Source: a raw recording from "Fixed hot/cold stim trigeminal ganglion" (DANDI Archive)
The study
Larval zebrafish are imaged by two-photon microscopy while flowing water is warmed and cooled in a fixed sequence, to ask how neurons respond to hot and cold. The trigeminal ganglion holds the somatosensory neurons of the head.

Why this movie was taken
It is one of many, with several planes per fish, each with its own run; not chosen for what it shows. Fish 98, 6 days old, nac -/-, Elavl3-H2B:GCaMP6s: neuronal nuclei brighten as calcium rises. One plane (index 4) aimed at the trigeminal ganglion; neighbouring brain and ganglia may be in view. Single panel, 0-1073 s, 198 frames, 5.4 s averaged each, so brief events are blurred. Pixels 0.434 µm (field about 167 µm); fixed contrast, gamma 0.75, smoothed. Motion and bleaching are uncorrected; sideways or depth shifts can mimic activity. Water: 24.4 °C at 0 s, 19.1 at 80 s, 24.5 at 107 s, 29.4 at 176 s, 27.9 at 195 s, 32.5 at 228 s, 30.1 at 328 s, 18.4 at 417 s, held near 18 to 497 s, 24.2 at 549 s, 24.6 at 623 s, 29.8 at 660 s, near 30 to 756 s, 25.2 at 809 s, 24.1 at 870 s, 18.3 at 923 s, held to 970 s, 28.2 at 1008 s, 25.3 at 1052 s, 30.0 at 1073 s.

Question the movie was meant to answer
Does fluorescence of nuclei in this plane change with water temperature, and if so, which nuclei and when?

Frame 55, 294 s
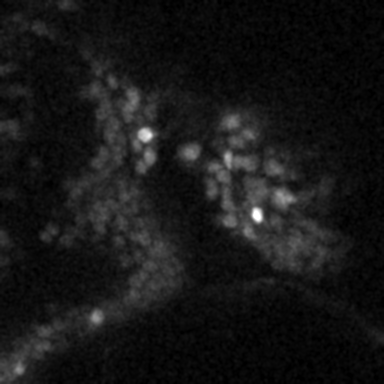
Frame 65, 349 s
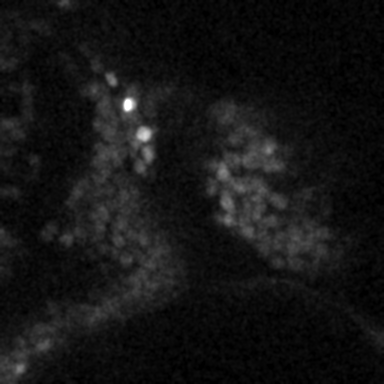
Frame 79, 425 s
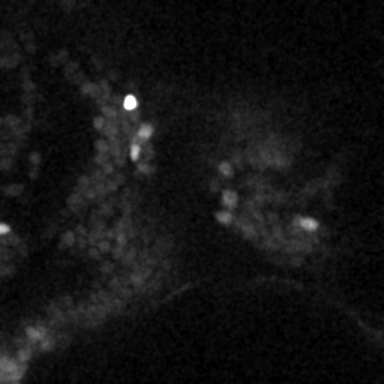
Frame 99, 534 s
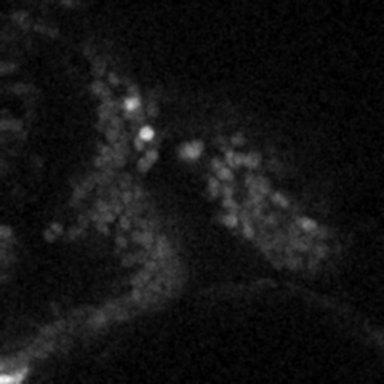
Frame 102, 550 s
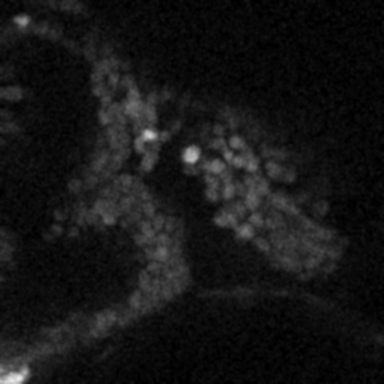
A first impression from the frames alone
A possible warm-offset cell next to the cold candidate: the round nucleus brightens as heat ends and hands over to the cold cell in both long cycles. Seen: the round nucleus is moderate at 294-305 s and bright at 332 and 365 s as water falls from about 30 to 25 °C. It is a dim outline by 398 s, when its elongated neighbour starts to rise. The order repeats: round nucleus bright at 795, 806 and 822 s (near 25-26 °C) and faded by 855 s; elongated nucleus bright at 942 s near 18 °C. When the plane passes back through similar depths during cold hold and rewarming (490, 517, 534 s), the round nucleus is not bright, so depth alone does not easily explain it. Inference: two neighbouring cells may divide cooling into a warm-to-neutral part and a neutral-to-cold part, or the round cell may fire on relief from heat. The notes record its rise and fall but do not connect it to heat offset or to this sequence. It already brightens somewhat before cooling begins, and only two cycles are available.

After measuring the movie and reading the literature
A nucleus that brightens as warm water cools
In one young zebrafish, one nerve-cell nucleus beside the brain brightened both times that warm water cooled back toward room temperature, but not while the water warmed through the same range; a second recording of the same fish hints at the same thing but does not settle it.

What could not be shown comes first. The repeat in a second run is weak and not specific, the fixed stimulus order cannot isolate cooling from heat history, and no other fish showed such a cell (0 of 1 tested).

What is seen: one round nucleus in the small group between brain and trigeminal ganglion flares on 2 of 2 long cooling limbs of the main movie and is dark in the cold. The flares are sharp: the signal doubles from one 5.4 s frame to the next while the surrounding field barely changes. That suits calcium transients, not a drifting plane.

Depth does follow temperature here, so each frame was compared only with frames from other times that show similar surrounding tissue. At 24-28 °C the excess is then about +2.2 and +1.8 on the two cooling limbs and 0.0 while warming, whichever of nine settings is used within a modest range. The two neighbours in the same group show 0.2 or less, and none of 136 other nuclei has a larger cooling-warming difference. The reader's own refutation test, equal brightness on both limbs at matched depth, fails to refute.

In plane 3 of the same fish the nucleus also rises on 2 of 2 limbs, by +0.37 and +0.19. But there the neighbouring second cell has a larger cooling-warming difference, and 23 of 147 nuclei do as well as the round one. I count this as suggestive only.

The interpretation is partly supported. Initial cooling from 24 to 19 °C, with no heat before it, gives only about +0.2, and the later 24 to 18 °C limb has a median of zero. The elongated neighbour lights in 3 of 3 cold periods, including the first. The two therefore differ in temperature range. A handover is too strong: the sequence is direct in one cycle and about 100 s apart in the other. The round cell also flashed at 310 s, at 30.8 °C, and is slightly raised in late heat, so a delayed effect of warmth remains a serious rival.

It may not be alone. A trigeminal nucleus in plane 2 rises about fivefold on the same limbs and little at the first cooling, and some lateral ganglion nuclei in the main movie show differences of about 1-1.45. A class count was not above chance.

The record reports none of this. Offset and dynamic-cooling responses are known in flies, and cool-driven, warm-silenced afferents in mice; the likeliest zebrafish papers could not be opened. Inference: a candidate warm-range cooling cell, a new case of a known kind, resting on one nucleus in one fish. Random-order steps with volumetric imaging would decide.

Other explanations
1. Delayed response to long warmth, or an arousal or movement-related state late in heat (about 18%). For: excess of +0.16 to +0.19 in late heat, the 310 s flash at 30.8 °C, fixed stimulus order. Against: the strongest depth-corrected activity comes after 4-5 °C of cooling.

2. Spontaneous bursting that fell twice in these windows (about 8%). For: spiky, only two cycles, chosen after viewing. Against: no comparable burst elsewhere in the run and 0 of 179 shifts match.

3. Depth or sideways drift (about 6%). For: depth follows temperature, and sets a slow envelope. Plane 3 shows that residual drift or slow history effects can make a cooling-warming difference of 0.24-0.4 in ordinary cells. Against, in the main movie: the effect is 1.77, neighbours show 0.3 or less, it changes between frames without field motion, and the outline is in view but dim at 490 and 534 s.

4. Light from neighbours (about 3%). Against: tight disc keeps the effect; second and bottom cells lack it in the main movie.

'Relief from heat' cannot be separated from warm-range cooling. 'Handover' is not supported as a tight relay: direct in 1 of 2 cycles, about 100 s apart in the other.

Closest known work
Nearest opened: PMC10624821 (passages). Fly thermosensory projection neurons include responders active only at onset or offset of a thermal transient, and cold receptors give transient calcium spikes to cooling largely independent of absolute temperature. Same: offset and dynamic-cooling responses are an established kind. Differs: insect, and our nucleus gave little to cooling from 24 °C. Left as new: a single larval zebrafish candidate in or near the trigeminal ganglion whose response is limited to the warm-to-neutral range.

PMC7272120 (passages): mouse cool-driven C-fibres are active at rest and silenced by warming. Same: primary afferents carry temperature direction. Differs: mouse; the passages read describe no cell active only on cooling from heat.

PMC9946826 (passages): mouse cortex has transient and sustained cool responses. Differs: central, not selective for the warm range.

PMC5106201 and PMC2910000: abstracts only; sensory-neuron GCaMP in mouse and rat trigeminal heat afferents, no heat-offset cells mentioned.

From memory, not tested: zebrafish trigeminal heat ON/OFF cells (Haesemeyer 2018), mouse trigeminal or spinal thermal maps (Yarmolinsky 2016, Ran 2016). Two identifiers tried were not in the open collection.

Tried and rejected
AGAINST THE READING: in plane 3 the second cell has a larger cooling-warming difference than the round cell, and 23 of 147 nuclei equal or exceed it; by window excess the round nucleus ranks 10th of 133 there. The class screen gave 1, 2, 3, 2 and 0 hits (main, planes 3, 2, 0, fish 80), not above shift expectation in any movie; some hits look like heat or spontaneous cells. In the main movie several lateral ganglion nuclei also show large cooling-warming differences (0.96-1.45 near x 229-265, y 117-132), so the round cell is the largest but not alone; whether these are blurred cool cells was not resolved.

METHODS DROPPED: loose ROI maximum, which can catch the second cell's edge, replaced by the re-centred disc. Plane 2 falls off the main depth axis (similarity about 0.88), so its numbers for this nucleus were discarded.

COULD PROCESSING PRODUCE IT? Smoothing, fixed contrast and gamma cannot create rises in one nucleus and not its neighbours. Averaging 13 raw frames blurs fast events and could mix depths within a frame, but that would also alter the neighbours and the field similarity, which it did not. Bleaching is slow. The whole run is shown, so no excerpting. A single plane with uncorrected depth drift is the one real hazard.

